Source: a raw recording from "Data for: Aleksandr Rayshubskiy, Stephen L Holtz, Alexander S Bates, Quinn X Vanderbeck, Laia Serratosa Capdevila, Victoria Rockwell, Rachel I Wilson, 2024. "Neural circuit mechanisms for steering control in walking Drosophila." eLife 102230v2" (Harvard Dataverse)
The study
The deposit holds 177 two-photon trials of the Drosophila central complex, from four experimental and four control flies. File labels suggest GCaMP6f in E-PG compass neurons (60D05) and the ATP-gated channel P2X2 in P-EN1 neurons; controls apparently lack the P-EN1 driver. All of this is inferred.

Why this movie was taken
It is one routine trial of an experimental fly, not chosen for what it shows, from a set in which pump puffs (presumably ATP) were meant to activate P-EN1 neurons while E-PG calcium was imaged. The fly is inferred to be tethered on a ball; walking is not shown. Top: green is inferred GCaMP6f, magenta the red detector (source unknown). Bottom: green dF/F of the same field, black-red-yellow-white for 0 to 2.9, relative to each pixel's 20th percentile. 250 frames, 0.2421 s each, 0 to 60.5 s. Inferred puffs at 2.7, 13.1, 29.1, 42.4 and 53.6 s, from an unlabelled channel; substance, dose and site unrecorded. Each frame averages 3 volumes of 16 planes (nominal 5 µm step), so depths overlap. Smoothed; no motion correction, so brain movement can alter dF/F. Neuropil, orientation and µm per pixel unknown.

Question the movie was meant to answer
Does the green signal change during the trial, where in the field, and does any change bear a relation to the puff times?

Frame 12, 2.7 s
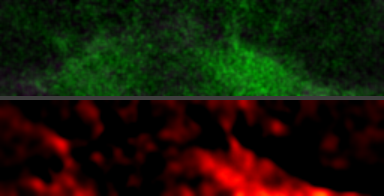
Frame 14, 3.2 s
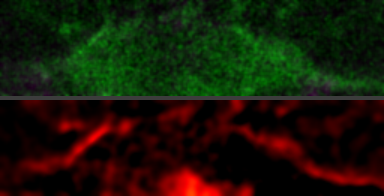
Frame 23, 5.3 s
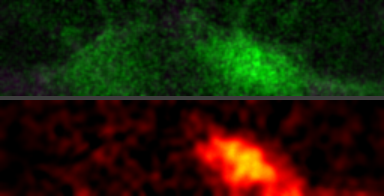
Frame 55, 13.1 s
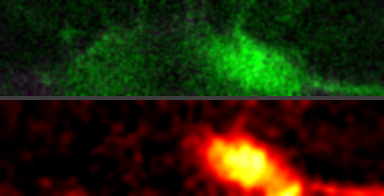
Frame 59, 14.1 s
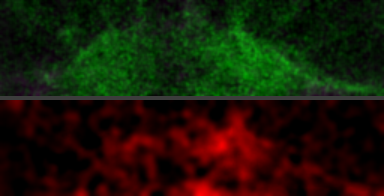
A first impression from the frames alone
Puffs repeatedly ignite an E-PG bump at one site the spontaneous bump does not otherwise occupy. Frames: a solid midline GCaMP6f patch appears within about half a second to a second of puffs 1, 3, 4 and 5 (3.2, 29.6, 42.8, 54.4 s), lasts 1 to 3 s, and reaches no comparable strength away from a puff. Puff 5 ignites it although the usual lobe was nearly quiet. Larger displacement in the same direction at 20.7 and 23.3 s left the midline dark. Knowledge: P-EN cells project to the ellipsoid body with an offset and can move the bump. Inference: a fixed subset of P2X2-expressing P-EN1 cells is driven each time and seeds the same E-PG wedge, so the site may map the pipette's reach in the bridge. The true centre may lie beyond the cut edge.

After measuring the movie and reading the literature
Puffs send the fly's compass to one place
After all five inferred puffs in this recording, strongly after four, activity in the fly's compass left its usual place and appeared at one spot for a second or more, as the study's own Methods already describe.

In the fly's ellipsoid body, one patch of activity in the E-PG cells, the bump, marks heading. Here what activity there is before each puff sits in the right-hand lobe. After all five inferred puffs a patch rises at the midline on the lower field edge, strongly after four. Peaks are 1.72, 0.75, 1.84, 1.64 and 1.61 dF/F. The strong ones share one site to within about 15 pixels. Random puff times rarely match this (p=0.0003), and a test that does not choose the site in advance agrees (p=0.039; 0.033 after registration).

The sharpest check compares collapses of the right lobe. Three without a puff left the midline dark (0.20 or less); four at puffs lit it (0.75-1.84). The puff therefore matters to where activity goes next. It is less clear that it ends the old bump: the right lobe was already falling before puffs 1, 3 and 4.

Projection and averaging could shift or blur the patch, and its centre may lie outside the field. Depth motion cannot be excluded. They are unlikely to create it: registration in the plane preserves it, larger unpuffed shifts do not make it, and red changes do not account for puff 4. Two broader map tests were not significant in this movie (p=0.086, 0.094), and the midline reached 0.48 once away from puffs, at 60.0 s.

Two of two other experimental flies respond at their own site: five of six puffs in fly 22, three of three in fly 17. Neither control is puff-locked, but one of eight puffs in control fly 01 was followed by a similar rise, and control fly 03 is dim. The unpuffed trial of fly 23 shows no clear bump, so its silence says little.

What remains untested is the mechanism. All starts here were in one lobe, and fly 22 has only one clearly visible start, so pixels alone do not separate a fixed landing site from a fixed step. No movie is known to vary the pipette, so the idea that the site maps its reach is inference, as is a fixed set of driven P-EN1 cells.

The source paper supplies the rest. Its Methods place the ATP pipette in the bridge and say the bump tended to jump to the same location in every trial, a fact used to time puffs by hand for large jumps. Figure 4 captions describe the jump and its control. Only the pixel measurements here are additional. The finding is real, repeats, and is already in print.

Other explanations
1. Fixed angular step from a similar starting lobe, not a fixed landing site. For: all five starts here, and all three in fly 17, are in one lobe; experimenters timed puffs by hand to make jumps large. Against: 4 weak starts and 1 strong start in fly 22 precede one site, and the authors report a common location; neither is decisive in pixels. About 20% for this movie taken alone, about 8% given the paper's statement.
2. Brain movement or focus change at the puff. For: 7 px jerk at puff 1; small diffuse green rises after puffs 3-5. Against: registration keeps the patch, larger unpuffed shifts do not make it. Depth motion not excluded. About 2%.
3. Dye bleed-through into green. Midline red changes 0.77, -0.16, 0.88, 0.05, 0.98 (sd 1.17) partly follow green (small at puff 2), but puff 4 has 0.05 red with 1.64 green. About 1%.
4. Coincidental spontaneous movement, favoured by right-lobe decline before puffs 1, 3 and 4. Against: timing tests, 3 of 3 unpuffed collapses with a dark midline, controls. About 1%.

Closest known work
PMC12279373 (opened): source of these data; same manipulation and same-location jump. What is left as new is only the per-movie pixel measurement and timing tests.
Green et al. 2019 (cited there for P-EN1 micro-stimulation and bump jumps; not found in searches, not opened).
PMC5440168 (not opened, abstract opening seen): neurons encoding heading and angular velocity whose connectivity updates the compass; no puff landing site in the text seen.
PMC10881393 (passages read): focal FC2 stimulation defines goal angles; different cell type, no P-EN puffs in those passages.

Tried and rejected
Post-puff map correlation (0.43, p=0.086) and change magnitude (p=0.094) were not significant in this movie, though the latter detected fly 17 (p=0.0005). Fly 22 pre-puff decorrelation was first taken as evidence of start-independence and is withdrawn as strong evidence, because most starts are too faint. A sharp right-lobe collapse caused by each puff was narrowed, since decline had begun before puffs 1, 3 and 4. First registration script failed and was rewritten. Saturation 0.03%, no near-duplicate frames.

